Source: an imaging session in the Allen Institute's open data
# Twice the reward from a neuron that was already good enough: a change of controller in mouse motor cortex

In this session a mouse earned water with the activity of one neuron in its motor cortex. After eleven minutes of poor results, control passed to a second, busier neuron, and the reward rate doubled. The obvious reading is that the mouse learned to drive the second cell. Yet that cell became less active once it mattered, and its earlier activity would have won just as often.

Each cell was watched both with and without control over the water. The comparison shows a circuit whose cells already had places in the trial and mostly kept them. One cell answered the start of a trial. Seven fell nearly silent after a win, and six others took over. The largest lasting change of the day came in a bystander, the busiest cell of all, which abruptly almost stopped.

## The circuit and the task

The cells lay 125 micrometres deep in primary motor cortex, at the top of layer 2/3. Excitatory neurons in this layer receive sensory, frontal and thalamic input, excite one another, and drive the deeper cells that carry commands out of the cortex. In this 101-day-old male they made the calcium indicator GCaMP6s, which brightens when a cell fires. The experimenter chose 25 cells, which were imaged about 19 times a second.

A "burst" here means a rise in fluorescence to at least 50% above baseline, which probably takes several spikes. Bursts were rare. The median cell produced fewer than two a minute and spent 3% of the task above that level.

Each trial began, once the controlling cell was quiet, with a water spout pulling back and a tone sounding. That cell's fluorescence then stepped the spout toward the mouth, with a delay of about a tenth of a second. Nine steps, or 6 millimetres, within ten seconds won a drop of water, released at the next lick. The spout also crept forward with no bursts at all, so even failed trials gained four to eight steps. One good burst could finish the job.

After five minutes of rest, the cell called A here had control for 47 trials. Cell B then had it for 64. The mouse's training history is unknown, but its imaging window was only 19 days old, so this was probably an early session.

Every trial, won or lost, was followed by one to four seconds of blue light, which the records call photostimulation. A virus had also been injected into the cortex. Neither its contents nor the light's target is recorded, so the light may have acted on the circuit, including its ability to learn.

Learning in this task is usually quick. Daie and colleagues (2026, bioRxiv preprint) found that success climbs over tens of trials, and that the controlling cell's response roughly doubles by the fortieth while most neighbours change little. This session showed no such clear rise.

## The second cell was good enough before it was chosen

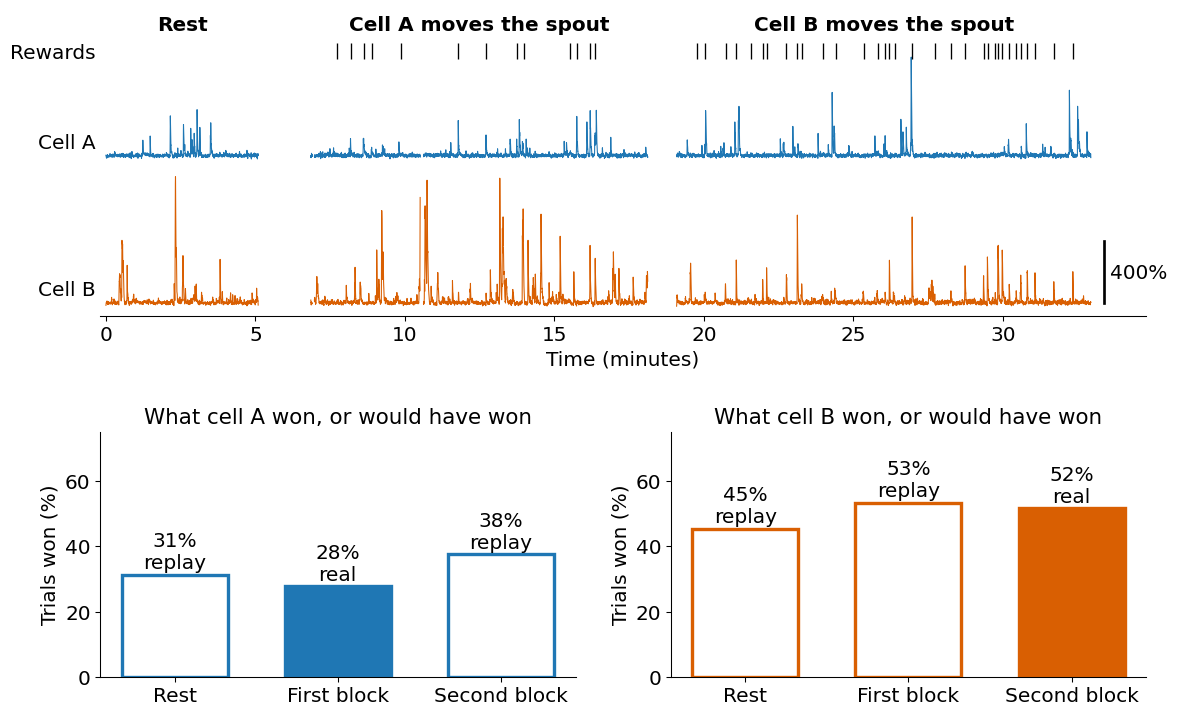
Cell A won 13 of 47 trials (28%), or 1.2 rewards a minute. Cell B won 33 of 64 (52%), or 2.4 a minute. Neither improved reliably while in control, though so few trials could hide a moderate gain. A won 6 trials in the first half of its block and 7 in the second, and B won 15 and then 18. The experimenter lowered the activity threshold a few times, but only about as fast as the image dimmed.

Because the spout obeys a simple rule, any stretch of a cell's activity can be replayed to ask what it would have earned. A version of that rule fitted to these trials reproduced 108 of the 111 real outcomes. Replayed in this way, B would have won 53% of trials during the first block, when it had no influence on the spout, and about as many with its timing scrambled. Even its activity at rest would have won about 45%, a rough figure from only five minutes.

Cell A did no better in control than out of it. Its resting activity would have won 31%, and its activity after losing control 38%. Sliding its trace to random times relative to the trials gave 30%, so its real timing added nothing. A did offer one hint of learning: its burst rate rose to 2.7 a minute in the last third of its block. With only 23 bursts, that could be chance (p = 0.09, comparing halves).

The choice of cell, helped by slightly more generous settings for B, is therefore enough to explain the better second block. Why A taught the circuit so little is unknown. The blue light is one candidate and scarce feedback another. Thirteen rewards are few examples from which to discover which neuron matters, and a spout that also creeps by itself blurs the lesson.

## Cell B already answered the start of a trial

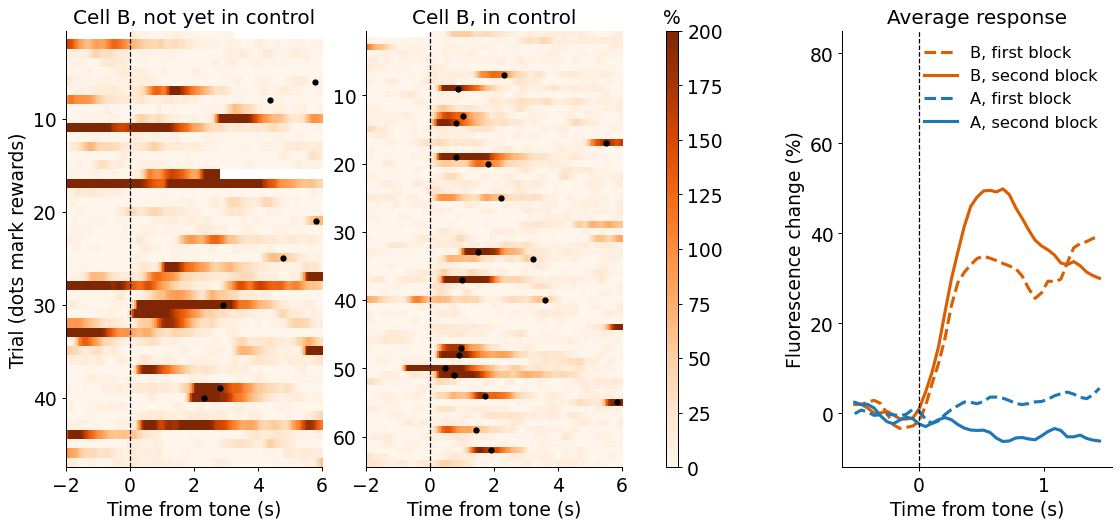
B had the largest trial-start response of the 25 cells in both blocks. While A was in control, B burst within a second of the tone on 11 of 47 trials (23%), where chance would give 8%. Once in control, it did so on 12 of 64 (19%), against a chance level of 5%. These bursts reached half height a median of 0.43 seconds after the tone in the first block and 0.27 seconds in the second.

Averaged over all trials, B's fluorescence rose by 30% before the handover and 43% after it, a difference within the trial-to-trial scatter (p = 0.14). It reached the same level in both blocks and simply started lower in the second, when trials waited for it to be quiet. Cell A had no such response in either block. Brain movement at the tone was under half a micrometre, and B's response survived removal of the background signal shared by all the cells.

What changed was the value of the response. In the second block, 11 of the 12 early bursts brought water, with the spout arriving in a median of 0.8 seconds. Trials without an early burst succeeded 42% of the time. Sixteen of B's 33 wins took under 2.5 seconds, compared with one of A's 13.

Three other cells rose by 11 to 18% at trial start in the second block, though only one clearly did so in the first. These three partners also rose with B's bursts in the second block. Each had large bursts of its own, so none was a copy of B, but their small shared rises could include light from nearby fibres.

The probable source is a common input that arrives when a trial opens and pushes B into a burst about one time in five. That input could carry the tone, the sensation of the retreating spout, or a movement the mouse makes in reply. Daie and colleagues normally avoid choosing cells with strong start responses, because such cells can support good performance without changing.

## Control made cell B no busier

Reinforcement should make a rewarded event more frequent. B's burst rate instead fell from 4.7 a minute in the first block to 2.8 in the second (p = 0.02, or 0.1 if overlapping bursts count as one), against 3.6 at rest. Its mean signal above baseline halved. The 23 cells that never had control slowed only from 1.9 to 1.7 bursts a minute. B's baseline brightness faded by 9%, about the same as everyone else's, which argues against a loss of focus.

About a third of the fall follows from success itself: B goes silent after water, and these pauses grew from 14% to 27% of the time. B also quietened in the four seconds after a failed trial, which include the blue light. It burst there on 16 of 33 occasions in the first block and on 4 of 30 in the second (p = 0.003). Its remaining activity was well placed: random timing would have won 41% of trials instead of 52%.

This could be a subtle form of learning, in which a cell keeps its useful response and sheds the rest. Several things count against that reading. The low rate was present from the first third of the block, and four bystander cells slowed by a similar proportion. Failures in the second block were, by definition, trials on which B was already quiet. Comparing them with equally quiet first-block failures weakens the difference (6 of 16 against 4 of 30, p = 0.07). And a cell that ends trials by bursting will tend to look well timed.

A plainer guess is that B fires with some movement or effort, and that a mouse being paid twice as often makes fewer such efforts.

## Reward silences the cells that were active in the trial

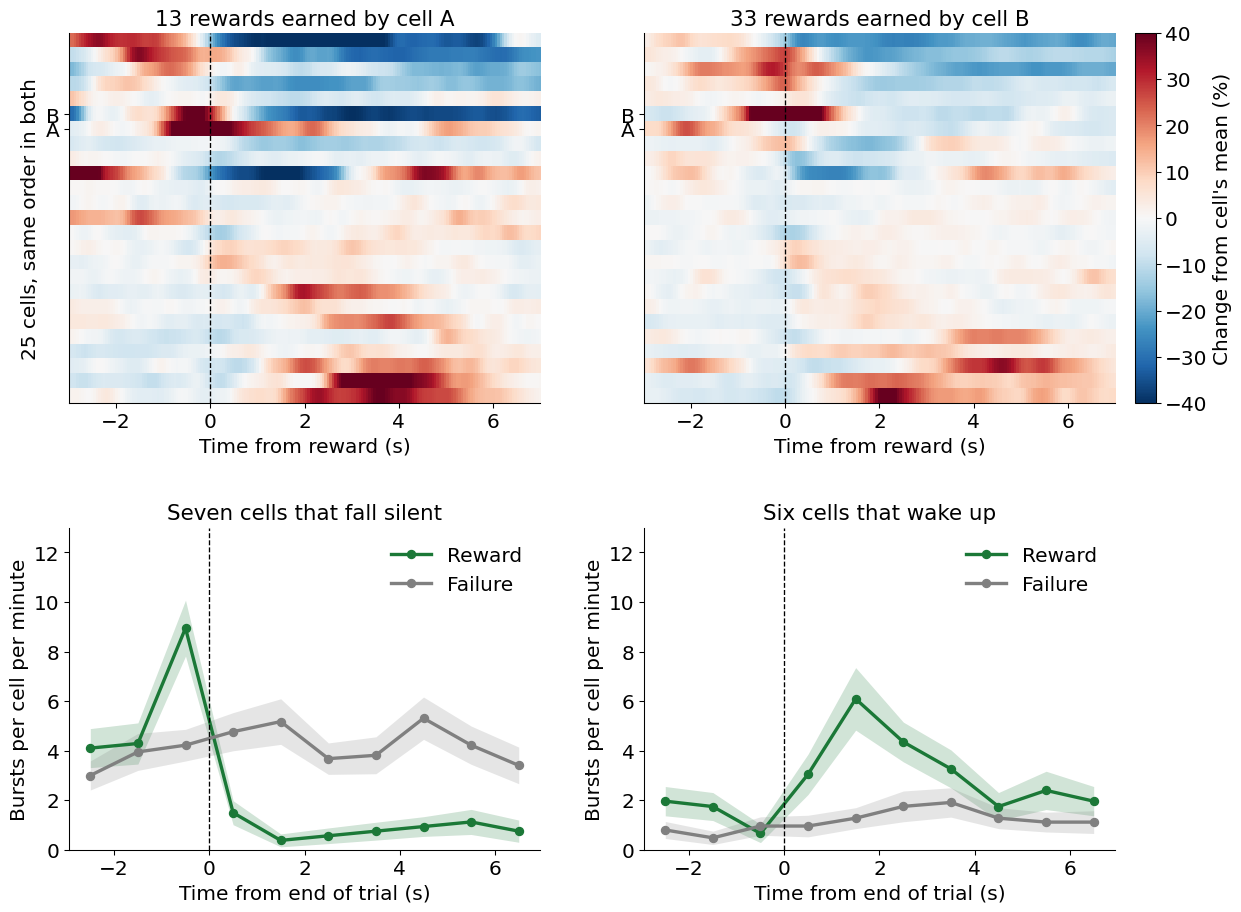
Reward, or the drinking that came with it, reached far more cells than the tone did. Between one and five seconds after the water, 16 of the 25 departed reliably from their usual level. Seven went down, including B, its three start-of-trial partners and the busiest cell in the sample.

These seven averaged 3.8 bursts per cell per minute during trials. In the five seconds after a reward they averaged 0.75, a fall of 80%. After a failure they carried on at 4.5. B itself burst once in the 46 periods following a reward, where its rate at other times predicts 14 bursts. The silence began within the first second and lasted about seven, until the next trial opened. The main bout of licking ran for a median of only 1.6 seconds. A few more licks usually followed, but the silence was just as deep between them.

The cells were not simply spent. When B burst in the first block and no water followed, the group continued at 4.3 bursts a minute. When A earned the water, the group fell silent all the same. Cells identified from the second block alone showed the effect in the first, with 1.5 bursts a minute after rewards and 5.8 after failures.

The blue-light period cannot explain it either. The silence began before that period, and the same period after failures silenced nothing. Licking shifted the brain by about 2 micrometres, but the shift had largely gone by the third second.

Monkey motor cortex also contains neurons that fire more after unrewarded than rewarded trials (Ramkumar and colleagues, 2016, PLoS One). Here the contrast came mainly from a fall after success. The likeliest mechanism is withdrawal of the input that drives these cells while the mouse is waiting or trying, perhaps reinforced by local inhibition. The recording cannot separate the two.

## A different set of cells takes over, late and unreliably

Nine cells went up after reward. Three of them averaged only 3% or less above the background and may reflect surrounding fibres, since the background itself brightened by about 6% during licking. The other six produced distinct bursts. Their rate tripled, from 1.3 per cell per minute during trials to 3.8 after reward, and was only 1.5 after failure. Cells identified from the second block alone gave a weaker contrast in the first, 4.7 after rewards and 2.5 after failures. With one group falling and another rising, the rate of the whole sample changed little, from 2.0 to 1.6.

The six did not mark the moment of reward. Their median delays ranged from 1.4 to 3.0 seconds, around or after the end of the first licking bout. Each burst after only 6 to 17 of the 46 rewards, so successive drops recruited different combinations of cells.

On average, though, each cell's preference was very stable. Across the 23 bystanders, the response to rewards earned by A predicted the response to rewards earned by B with a correlation of 0.93.

Reward is known to excite VIP interneurons across the cortex, including motor cortex (Szadai and colleagues, 2022, eLife). Those cells inhibit other inhibitory cells and could release a subset of excitatory neurons. The long, variable delays seen here fit at least as well with swallowing, the end of licking or a shift of posture. These cells may belong to what the mouse does after drinking.

## The busiest cell switches off

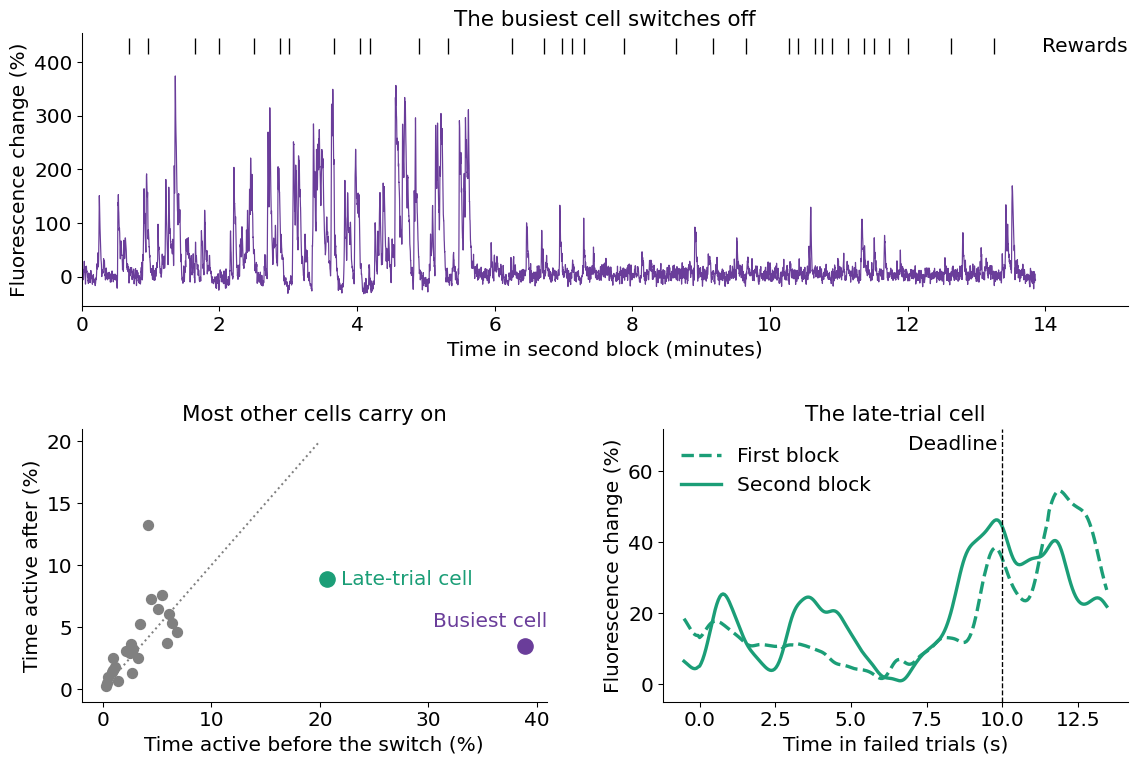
One bystander was active far more than any other. It spent 22% of the rest period above the burst level, 30% of the first block and 39% of the opening 5.7 minutes of the second. Then, from one trial to the next, it nearly stopped. For the remaining eight minutes it was active 3.5% of the time, and its burst rate fell from 9.0 to 1.7 a minute. It went 474 seconds without a large burst, far longer than earlier in the task. But it had been just as quiet for about 160 seconds at rest, so it seems to move between a busy and a quiet state.

The circuit as a whole did not go quiet. The other 24 cells averaged 1.6 bursts a minute before and 1.7 after, although one halved its active time and another tripled it. The mouse kept working, winning 12 of 27 trials before and 21 of 37 after. The brain moved by less than half a micrometre across the switch, and the cell still gave occasional small bursts, so it had not left the image.

A second cell showed a comparable episode at the opening of the task. This partner of B was active 51% of the time over the first six trials and 6% for the rest of the block. It did not flare again when the second block began. Starting work may have roused it, or the free water offered on the first three trials.

The cause of the busiest cell's switch is a guess. At rest, its activity tracked small sustained shifts in brain position, a hint that it follows posture. The mouse may have moved a limb and left it there, although no such shift marked the switch. The switch also coincided with one of the experimenter's threshold adjustments, though three earlier ones had no such effect. Whatever the cause, an unrewarded cell's active time changed elevenfold, far more than that of either rewarded cell. Had it been the controller, the same event would have looked like a collapse of skill.

## One cell rises late in the trial, as the spout draws near

Another of B's partners was almost silent at rest, with 0.6 bursts a minute, but produced four to five a minute during the task. On failed trials its signal averaged about 15% over most of the trial, dipping to 5% around six or seven seconds. In the last second and a half before the deadline it reached 25% in the first block and 41% in the second. A minority of large bursts supplied much of these averages.

No other cell showed a reliable late rise, and this one persisted on trials where the tongue had not touched the spout. It probably reflects the spout's approach more than a sense of time. Across all trials, the cell burst 3.6 times a minute with the spout far away and 10.6 times with it near, a relation clearer in the second block. Elapsed time added nothing once the spout's position was allowed for, and the signal stayed high after the deadline, before the spout withdrew. The cell may sense the spout or help prepare a lick. As one cell picked out from 25, it is the most tentative of these findings.

## What this session says about the circuit

In this mouse, the upper layer of motor cortex alternated between two sets of cells, one active while water was still to be won and one after it arrived. The task reshaped who was active: cells' burst rates correlated at 0.92 between the two blocks, but at only 0.47 to 0.62 between task and rest. Which neuron held control made much less difference. Success depended mostly on how active that neuron already was.

These are 25 hand-picked cells over 25 minutes of work, with a light of unknown effect after every trial, so they say little about how well this circuit can learn. No pupil or body measurements were available. Movement explains much neural activity in mice, especially in motor regions (Wang and colleagues, 2025, Nature Neuroscience), so any of these signals could reflect what the body was doing. The firm lesson is narrower: a brain-computer interface can double its yield by changing cells, without the new cell becoming any more active than it already was.

